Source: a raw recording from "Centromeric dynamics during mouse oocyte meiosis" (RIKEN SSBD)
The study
Confocal time-lapses of mouse oocytes in meiosis, on SUMO, PIAS ligases, Sgo2 and PP2A at centromeres, and on centromeric cohesion.

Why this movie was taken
It is one of several recordings of oocytes expressing a dominant-negative PIAS fusion tethered to kinetochores through CENP-C, with either a cleavable Rec8 fragment or, as here, one that is non-cleavable by its name (nc). The file name says "mut" but does not mention PIAS, so the construct rests on the caption. Left: maximum projection of 10 planes 2.6 µm apart; green is mNeonGreen on the fusion, magenta is H2B-mCherry (chromosomes). Right: transmitted light, middle plane only. Field 30 µm per panel, 0.119 µm per pixel; 145 frames, about 5.58 min apart, 0 to 803.2 min; 31 frames are missing and black. The stage at the first frame and any treatment times are not recorded. Whole-field jumps are probably re-centring. Images are smoothed, gamma 0.8, with fixed contrast per channel, so weak green may be mostly background; bleaching is uncorrected. Depth is lost in the projection, and objects may leave the field.
Question the movie was meant to answer (inferred from the record): in an oocyte expressing the non-cleavable fusion, where is the green signal, does it change over time, and how do the chromosomes behave?

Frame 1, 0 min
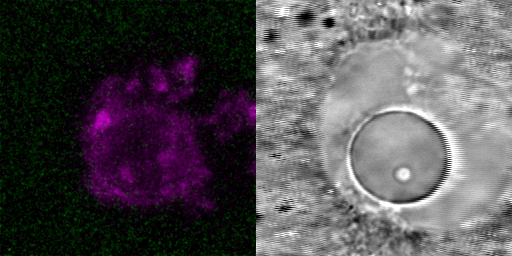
This is a mouse oocyte still arrested in prophase I, with an intact nucleus (the germinal vesicle). Transmitted light shows smooth nucleoplasm set apart from granular cytoplasm, enclosing a large round nucleolus about 12 µm across with a small vacuole-like inclusion. H2B-mCherry shows chromatin wrapped diffusely around the nucleolus, with denser clumps there and elsewhere in the nucleus. No individual bivalents can be resolved, so condensation for division is not yet evident.

In mouse oocytes generally, the nuclear envelope breaks down when meiosis resumes, and 20 bivalents condense and align on a spindle. At anaphase I, separase cleaves Rec8 cohesin along the arms, freeing homologues, while Sgo2–PP2A protects centromeric Rec8 so that sister chromatids stay paired until meiosis II.

The experiment places a dominant-negative PIAS at kinetochores to disturb local SUMO ligase activity. The Rec8 fragment is probably a separase-sensitive linker; the non-cleavable version should keep the fusion tethered through anaphase, while endogenous Rec8 remains cleavable.

The mNeonGreen fusion forms no convincing centromeric foci and appears to be held outside the nucleus: averaged over area, its faint signal is several times stronger in the cytoplasm than in the germinal vesicle. Cytoplasmic autofluorescence could contribute, but a pool of fusion kept from the chromosomes by the envelope is the simplest reading.

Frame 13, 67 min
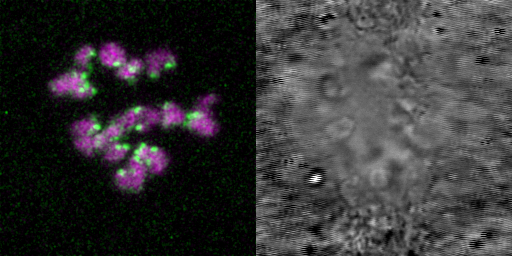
The oocyte has resumed meiosis and entered prometaphase I. The nucleolus, still round at 17 min, has disassembled by 22 min, as chromatin collapses into its place. The nuclear outline is blurring by then and is lost soon after, consistent with envelope breakdown driven by rising CDK1 activity. So the oocyte was probably already leaving arrest at the first frame.

The chromatin first compacts as a tangled mass, then resolves by 45–67 min into compact bodies, probably bivalents, some still touching. They are dispersed around a chromatin-poor space with no plate, perhaps pushed outward by an assembling spindle, which is unlabelled here.

The mNeonGreen fusion stays several-fold weaker in the nucleus than in the cytoplasm until 17 min, and by 22 min that difference has largely gone. It then hazes the chromatin at 28 min, forms sharp foci by 33 min and is brighter by 45 min. Many foci sit at chromosome edges, as expected for kinetochores on telocentric mouse chromosomes, but at 45–61 min the fusion also coats whole chromosome bodies. The cytoplasmic signal falls by about half meanwhile, so a previously excluded pool evidently drains onto the chromosomes once the envelope opens; CDK1-dependent binding may add to this.

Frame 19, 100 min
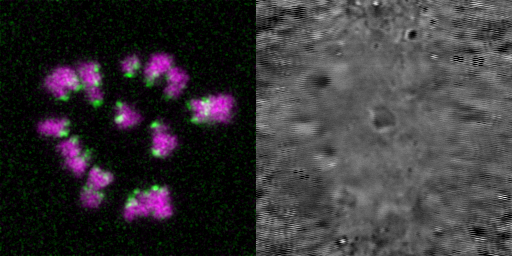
The oocyte is still in prometaphase I, and its bivalents are moving apart into a loose ring. The chromatin band that crossed the middle at 67 min opens up by 78 min, and the ring then widens modestly, to about 23 µm across. Fusion foci mark kinetochores mostly on the inward faces of the peripheral chromosomes by 78–89 min, while chromosome bodies point outward.

In other mouse oocytes, chromosomes gather around an early spindle with kinetochores inward and arms pushed outward by chromokinesins. That probably explains this pattern, strengthening the earlier guess of an unseen spindle, although microtubules are unlabelled. The two central bodies may lie above or below that spindle, flattened into view by the projection.

An elongated body with about four foci at 78 min becomes two bodies with two each by 89 min, which separate by 100 min. They are probably neighbouring bivalents losing contact, each keeping two homologous kinetochores, rather than homologues dividing. The fusion is meanwhile becoming restricted to kinetochores: its haze over the chromosome bodies weakens by about two fifths between 67 and 100 min, while the foci hold their brightness. The weaker, arm-bound fraction is probably being released or bleached without being replaced.

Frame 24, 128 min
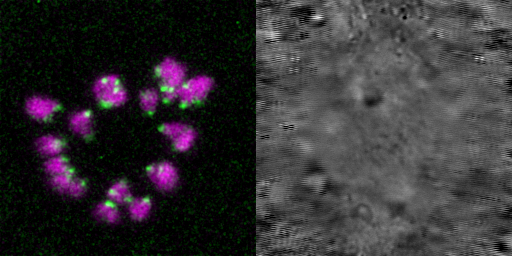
The oocyte remains in prometaphase I, and its bivalents now form a clearer ring, still about 22 µm across, around a chromatin-free centre. Two bodies lay in the middle at 106 min, but by 123 min none did. The right-hand one probably moved a short way outward to join the rim; the other cannot be traced across the missing frames.

Many fusion foci still face inward, and several chromosomes taper toward a bright focus, perhaps because microtubules are pulling on kinetochores while the arms are pushed outward. In other mouse oocytes, chromosomes form a similar prometaphase belt around the early spindle before biorienting. An end-on view of such a belt could look like this, but tilting of the whole assembly could also have cleared the centre in projection.

Two neighbouring bodies at 123 min overlap by 128 min into one multi-focus mass, so contacts remain changeable. The fusion stays at kinetochores without clear change in brightness, and no plate or homologue separation is evident.

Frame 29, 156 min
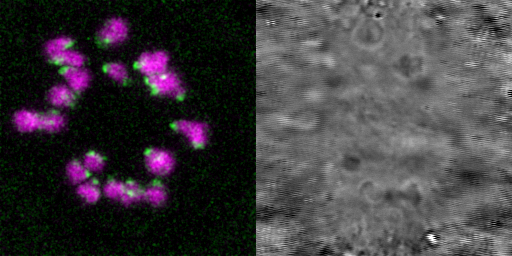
The oocyte is still in prometaphase I, and its bivalents hold their ring while the clusters along the rim loosen. The ring and its chromatin-free centre change little in size, about 23-24 µm and 8-9 µm across. The large multi-focus mass shows a second body emerging by 145 min, and the neighbouring group spreads into separate chromosomes, one of which moves outward. Others touch again by 156 min, so contacts still come and go. About 18 bodies are distinguishable, which fits 20 intact bivalents with some overlap, so the splitting clusters are probably bivalents parting from each other, not homologues separating.

A persistent microtubule mass holding the arms outward could explain the stable ring. Many fusion foci still face the centre, but one small bivalent on the inner rim repeatedly shows foci at opposite ends, perhaps with its homologous kinetochores pulled apart. Its attachments cannot be judged without microtubules. The fusion remains on kinetochores with no sustained brightness change, and no plate has formed.

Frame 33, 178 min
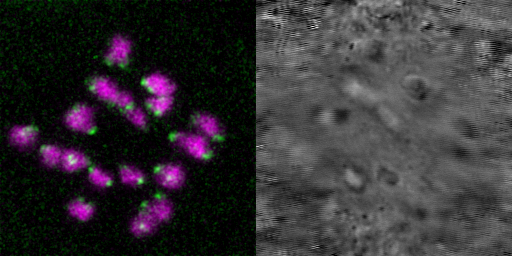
The oocyte is still in prometaphase I, but its bivalents are moving from a simple ring toward a shared axis. The small inner bivalent lines up by 173 min with chromosomes from the neighbouring cluster, in a diagonal file with fusion foci along its length. By 178 min several bivalents elsewhere carry foci at opposite ends along roughly the same diagonal. This is probably early biorientation, with homologous kinetochores pulled toward opposite sides of a spindle turning bipolar, though its poles are unlabelled and other bivalents, with clustered foci, do not fit yet.

One bivalent leaves the lower rim and crosses about 5 µm to the opposite group by 173 min, probably by kinetochore transport. Another leaves the multi-focus mass by 167 min and joins its neighbour by 178 min, when the mass itself resolves into two bodies. The chromatin-free centre narrows to about 7 µm in one direction, through these movements or tilting. The fusion stays on kinetochores, without sustained brightness change; there is no plate yet.

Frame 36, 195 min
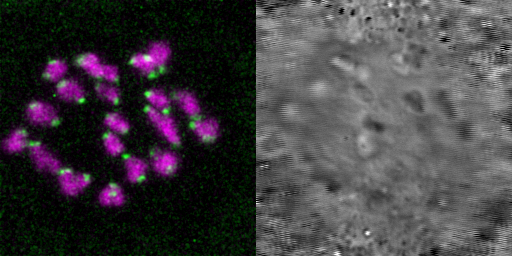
More of the bivalents are now being stretched along one shared axis, which strengthens the case for biorientation in prometaphase I. By 184 min, several bivalents with fusion foci at opposite ends line up along the diagonal noted earlier. At 195 min, a slender bivalent about 5.5 µm long has a focus near each end, and several small ones nearby are similarly oriented. Their homologous kinetochores are probably pulled toward opposite poles while chiasmata, held by arm cohesion, resist. Others, including the overlapping upper mass and the lowest body, still show clustered foci; some may be poorly attached or seen end-on.

The ring is also losing its open centre. Two small bivalents, probably those on the inner lower rim at 184 min, lie nearer the middle by 195 min, although a missing frame and whole-field drift make their path uncertain. The upper file of touching chromosomes also loosens. Roughly 19–20 bodies are distinguishable, so homologues appear joined. The fusion stays on kinetochores without clear brightness change, and no compact plate has formed.

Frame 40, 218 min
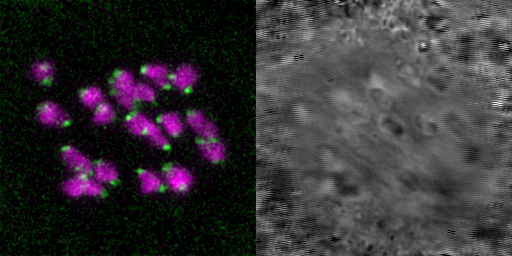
The oocyte is still in prometaphase I, and its bivalents are becoming more uniformly aligned with the shared diagonal axis. By 218 min most have fusion foci at opposite ends along it, including many of the rounder ones. This is the arrangement expected of biorientation, with homologous kinetochores pulled toward opposite poles. Faint transmitted-light streaks run roughly parallel to this axis and may be spindle fibres, though microtubules remain unlabelled.

Some outlying bivalents are probably congressing. Between 212 and 218 min, one at the upper left edge appears to move about 3 µm inward to meet a more central one, and another joins the lower-left group, which tightens into a four-body cluster. The original ring has given way to files and clusters, but chromosomes remain spread along the presumed spindle axis, so there is no metaphase plate.

About 19–20 bodies remain distinguishable, consistent with intact bivalents. The fusion stays on kinetochores without sustained brightness change, so its presence has not visibly prevented chromosome stretching or orientation.

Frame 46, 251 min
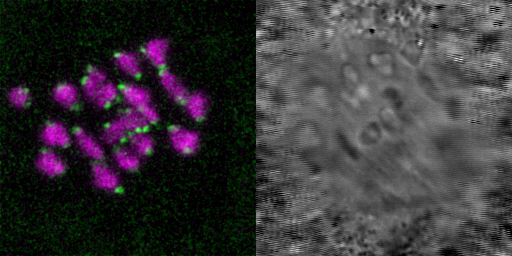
The oocyte is in late prometaphase I, and its bivalents are beginning to gather across the spindle axis, though loosely. The fairly scattered set at 218 min becomes, by 240-251 min, a broad band running roughly perpendicular to the diagonal along which most kinetochores are stretched. Excluding one outlier, its spread along that axis, chromosome ends included, narrows modestly, from about 21 to 17-18 µm, probably by congression of polar bivalents, although tilting could contribute. A slender bivalent about 4 µm long holds a fusion focus at each end, suggesting sustained tension.

The earlier four-body cluster has opened by 223 min, so that contact was transient. One rounded bivalent stays apart toward the upper-left pole, with no lasting progress inward. Near the centre, a faint elongated body at 251 min lies across the axis; it may be a reorienting bivalent or overlapping ones.

About 17-18 bodies are distinguishable, fitting 20 bivalents with overlap. The fusion stays on kinetochores without clear brightness change, and no compact metaphase plate has formed.

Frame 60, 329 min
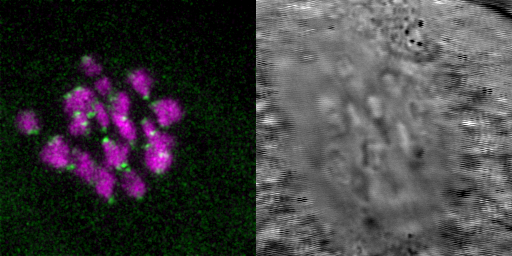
The oocyte remains in late prometaphase I, and its bivalents have not consolidated into a plate. The loose band at 251 min gains no sharper focus: by 329 min the group is nearly round, still about 18 µm along the stretching axis, so congression has stalled, though tilting could contribute. Most resolvable bivalents are still stretched, and their shared axis has become steeper by 318–329 min, probably because the spindle is turning.

Polar bivalents seem to come and go. By 257 min the upper-left outlier no longer lies apart and may have joined the neighbouring cluster. A lone body is outside that side again by 318 min, perhaps the same bivalent losing alignment. The long central body resolves into two bivalents arranged end to end. Two small, dim bodies at the upper edge may be separate bivalents or one overstretched pair; depth is lost here.

About 18 bodies are distinguishable, so general homologue separation is not evident. The fusion persists at kinetochores, but its chromosome-bound signal is down by about a fifth since 251 min while H2B-mCherry holds steady. Depth cannot easily explain that; bleaching or exchange of the bound fusion can. Diffuse fusion signal in the surrounding cytoplasm rises over the same period.

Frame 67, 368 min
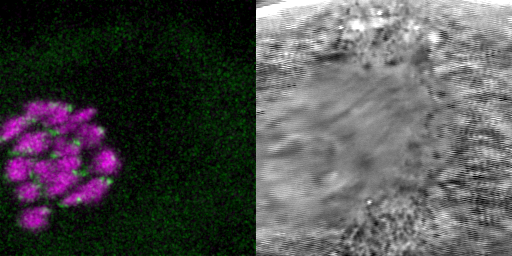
The oocyte's spindle is probably turning while its bivalents stay under tension, still without a metaphase plate. The shared stretching axis was steep at 329-335 min, oblique by 346, nearly horizontal by 357-363, and slopes the opposite way at 368 min, a turn of roughly 90°. Faint transmitted-light streaks now run along the new axis, which strengthens their reading as spindle fibres. Granular cytoplasm at two sides of the clear zone stays roughly in place, so the spindle seems to rotate within the oocyte, though some oocyte roll cannot be excluded.

The bivalents also pack more closely, probably through congression, tilt or both. The lone outlier rejoins the group by about 346 min, but another body sits apart at 368. The two small, dim bodies turn together and look like one slender body by 357, favouring a linked, stretched bivalent. The group now touches the field edge, so chromosome counts are unreliable. The fusion stays at kinetochores, many at opposite ends of bivalents, although its foci have dimmed by roughly a third since 329-335 min while H2B-mCherry has not. The loss is gradual and precedes any homologue separation, so it cannot be release by separase.

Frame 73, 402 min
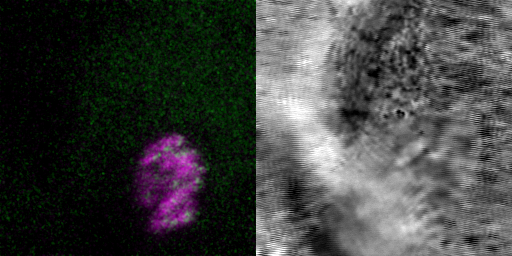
The oocyte has gone through anaphase I and is extruding a polar body. At 374 min the bivalents are still one broad group, with the lone body now against it. By 379 min the group is parting across the steepening spindle axis, with chromosomes still bridging its two halves, and by 390 min two clean sets lie about 27 µm apart. In mouse oocytes generally, APC/C activation frees separase, which cuts arm Rec8; that probably released the homologues here too. A tight plate evidently was not required.

At 390 min the surface is notched between the sets, and by 396 min a rounded lobe bulges beside the remaining set. This is probably cytokinesis, the lobe being the polar body; its set lies at the field edge, then leaves view after probable re-centring.

The fusion persists at kinetochores on both sets at 390 min, though dimmer than before anaphase, as expected of a non-cleavable linker. In the remaining set at 402 min, many foci lie on the side away from the presumed polar body, consistent with poleward-led kinetochores. Thus the fusion did not block homologue separation; sister cohesion cannot be judged in these packed chromosomes.

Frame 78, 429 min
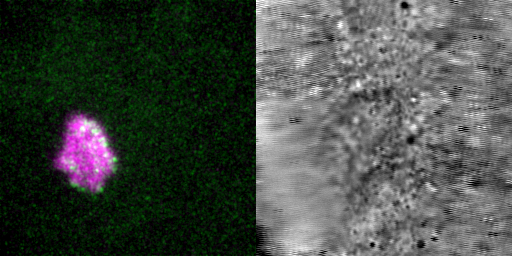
The retained chromosomes are clumping together after anaphase I, probably as the first spindle is remodelled into the meiosis II spindle. At 407 min the set is a hooked band around a chromatin-poor gap. By 424 min it is a more filled, angular mass, and at 429 min it measures about 7 by 9 µm, compared with 8 by 12 µm at 402 min. H2B-mCherry also looks brighter, as closer packing would produce, although a change in depth or viewing angle could add to both effects. In mouse oocytes generally, no interphase nucleus forms between the two divisions, and none is evident here.

The fusion remains as sharp foci, many along the face beside the granular cytoplasm, with others on the lower edge and within the mass. This suggests that poleward kinetochore orientation partly persists. Its signal roughly doubles between 402 and 429 min, faster than H2B-mCherry's, so more fusion is probably loading from the cytoplasm as well as being packed together. Retention well after homologue separation fits a linker that separase did not cut. The missing frames hide the main compaction, and the packing still prevents any judgement of sister cohesion.

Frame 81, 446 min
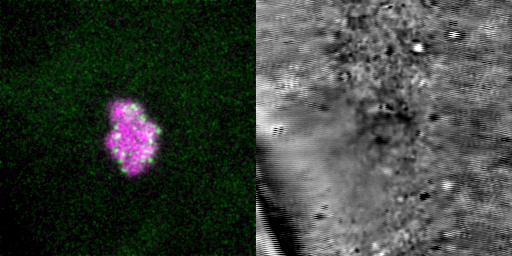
The retained chromosomes remain one compact mass after anaphase I, but their kinetochores are spreading over more of its surface. At 429 min fusion foci were concentrated along the face beside the granular cytoplasm, with fewer on the lower edge. By 441 min a distinct row lines the lower opposite flank, and by 446 min foci run along both long sides. The one-sided, poleward-led arrangement left by anaphase is therefore probably fading as kinetochores make new contacts with an assembling meiosis II spindle. Rotation of the mass or changing depth could also bring existing foci into view, and microtubules are unlabelled.

The mass narrows only slightly, to about 6 by 9 µm, so most compaction was already complete. No decondensation or nuclear envelope is evident. Its displacement largely follows the surrounding cytoplasm and cell edge, giving no clear evidence of chromosome transport. The fusion stays kinetochore-bound without sustained brightness change; sister kinetochores cannot be paired reliably, so cohesion remains unjudged.

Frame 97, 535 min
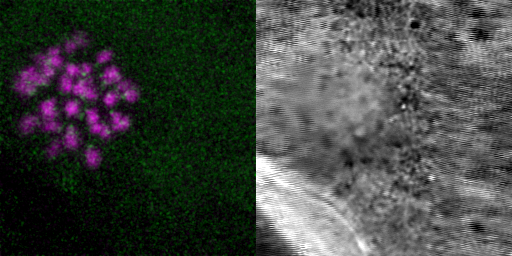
The retained chromosomes have broken out of their compact mass and scattered, without forming a metaphase II plate. One end protrudes by 469 min and has drawn out into a chain by 474 min, and separate bodies extend over about 20-25 µm by 491-519 min, some isolated. By 535 min they regroup into a loose patch about 15 µm across, so some microtubule-based gathering probably operates, although recentring and tilt could contribute.

In other mouse oocytes, Sgo2-PP2A protects centromeric cohesin, so paired sisters biorient and form a tight plate [PMC5612927]. Roughly 24-28 bodies are now distinguishable, somewhat more than the 20 dyads expected. Some sisters may therefore have separated prematurely, perhaps because local SUMO disruption weakened that protection. However, splayed arms of intact dyads could inflate this count, and prometaphase II or spindle defects could also scatter chromosomes.

The fusion falls sharply as the mass opens: its chromosome-bound signal is already lower at 469 min, about 60% down by 491 min and faint by 535 min, whereas total H2B-mCherry changes little. Unpacking explains part of the fading of individual foci, but a loss of bound fusion, by release or bleaching, is likely too. Faint foci cannot identify sister pairs reliably.

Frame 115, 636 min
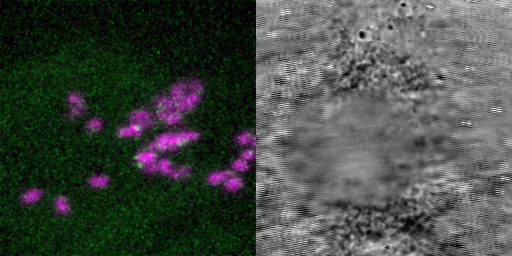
The retained chromosomes are losing their loose grouping and scattering widely, in what looks like a failed metaphase II alignment. Most stay in a patch about 14-16 µm across until about 600 min, but three bodies already lie outside it at 563 min, and stragglers come and go until the set draws together again at 591 min. Two bodies then leave by 597 min and three trail off by 602 min, and by 636 min chromosomes span about 29 µm and reach the field edge.

In other mouse oocytes, paired sisters hold a metaphase II plate because centromeric cohesion resists opposing pulls. Its loss would leave single chromatids drifting along the spindle, so this favours premature sister separation. Unattached or misattached dyads remain possible, however, and cropping and overlap prevent a count. An orderly anaphase II is unlikely, since there are no two equal sets and no cleavage is visible.

Fusion foci are again distinguishable at 552-602 min, so the faintness at 535 min was not complete loss and partly reflected depth. Few remain clear by 636 min, some at chromosome tips as expected of kinetochores, but sister pairs cannot be identified. The diffuse fusion in the cytoplasm keeps rising and lowers their contrast, so the oocyte is probably still making it.

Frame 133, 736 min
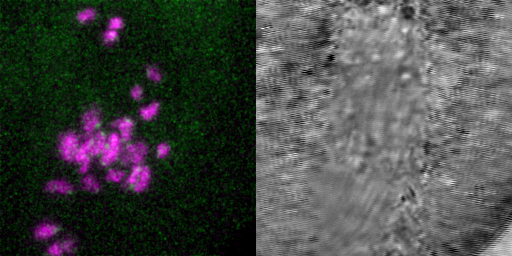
The oocyte has a meiosis II spindle that turns by roughly 90°, but it still cannot hold its chromosomes in a plate. At 653 min, faint transmitted-light streaks and elongated chromosomes share one axis; both tilt by 669 and stand nearly perpendicular to it by 720 min. This is probably spindle rotation, although the oocyte edge is in view by 720 min, so cell roll may contribute.

From 686 min a central group has stragglers beyond both ends along the new axis. The group looks denser by 736 min, yet the whole set still spans about 30 µm. The scattering at 636 min was therefore partly spread along a spindle, rather than simple loss of grouping.

About 24-28 bodies are distinguishable at 686 min, again somewhat above 20 dyads. Several small bodies show one clear focus, fitting single chromatids pulled toward either pole, though small intact dyads, or sister kinetochores too close to resolve, could look the same. Premature sister separation gains some support but is not proven.

Fusion foci remain recognisable at kinetochores through 720 min and are faint by 736. Neither cleavage nor orderly anaphase II is evident.

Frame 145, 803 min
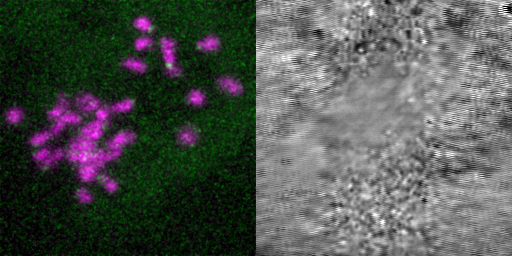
The oocyte ends the recording still in a disordered meiosis II, its chromosomes gathering briefly and then dispersing again. At 747 min most form a dense crosswise band with four bodies beyond one side, the closest approach to a plate here. By 770 min the band breaks into chains and separate bodies. By 781-803 min about eight bodies lie scattered beyond a loose group some 12 µm across. The clear zone and its faint streaks tilt from near-vertical to oblique by 781 min, so the spindle is probably turning again, though cell roll and re-centring contribute.

Microtubules evidently still move chromosomes, but alignment does not hold. Single chromatids lacking a cohesed partner would behave this way, although misattached dyads could too. The unequal, unfocused sets and absence of visible cleavage argue against orderly anaphase II.

The fusion stays as sparse, faint foci, some at chromosome tips, so some remains kinetochore-bound long after anaphase I, as a non-cleavable tether predicts. Weak foci and overlap leave premature sister separation likely but unproven; without a control, PIAS disruption cannot be assigned as its cause.

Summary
An oocyte must separate homologues at meiosis I while keeping sister chromatids paired for meiosis II. Here it starts in prophase I; its nucleolus is gone by 22 min and its nuclear outline soon after, as chromatin condenses. Bivalents form a ring with many kinetochores facing inward (78–156 min), probably around an unlabelled spindle. From about 178 min, increasing numbers stretch along a shared axis, consistent with biorientation, but they reach only a broad band, never a tight plate. The stretching axis turns by roughly 90° at 335–368 min. Homologues separate between 374 and 390 min, probably after separase cleaves arm Rec8, and a presumed polar body bulges out by 396 min. The retained chromosomes compact without visible nuclear re-formation (402–446 min), then scatter from about 469–474 min. They partly regroup at 535 and 747 min, but remain disordered at 803 min. Faint fibre-like streaks and chromosome movements suggest that a spindle is present but cannot hold them aligned.

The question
The movie answers partly. At 0–17 min the fusion appears excluded from the nucleus. It enters at about 22 min and forms kinetochore foci by 33 min, also coating chromosome bodies until about 100 min. The total chromosome-bound signal peaks near 50 min and then falls by about two thirds before anaphase I, first from the arms and later, after about 200 min, at the foci. Sister recordings of the cleavable version fade similarly in meiosis I, so this is bleaching or turnover, not cleavage. Foci persist on both separated sets at 390 min, brighten in the compact mass (424–446 min), fall again as it opens from 469 min, and stay sparse to 803 min, while cytoplasmic fusion accumulates. In two recordings of the cleavable version that pass anaphase I, foci largely vanish around it, so persistence here fits an uncut tether. Chromosome behaviour is clear in outline: homologues separate (379–390 min), then meiosis II alignment fails (491–803 min). Premature sister separation is possible but unproven. One cleavable-version oocyte also scatters after anaphase I, and no recording lacks the dominant-negative PIAS, so neither defect can be assigned to PIAS disruption or to the tether.

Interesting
1. The fusion loads abruptly at envelope breakdown, while the cytoplasmic signal falls by about half. Release from nuclear exclusion is well supported; CDK1-dependent binding may add to it. Holding oocytes in prophase, adding a nuclear localisation signal, or inhibiting CDK1 after breakdown could separate these.

2. The oocyte enters anaphase I from a broad group, soon after a lone body rejoins it. The checkpoint may accept stretched but unaligned bivalents, or be weakened. Absence of a tight plate is fairly certain, though tilt blurs it; checkpoint weakness is speculative. Mad2 and securin imaging beside a control fusion, plus a nocodazole challenge, would test this.

3. Chromosomes stay compact until 446 min, then scatter into roughly 24–28 bodies, somewhat above 20 dyads. Sister cohesion may fail after anaphase I, or be lost then and exposed only by meiosis II spindle forces. Confidence is low to moderate, since splayed arms inflate counts and small isolated bodies could be small dyads. Chromosome spreads at 400–550 min, with Rec8, Sgo2 and kinetochore staining, could decide.

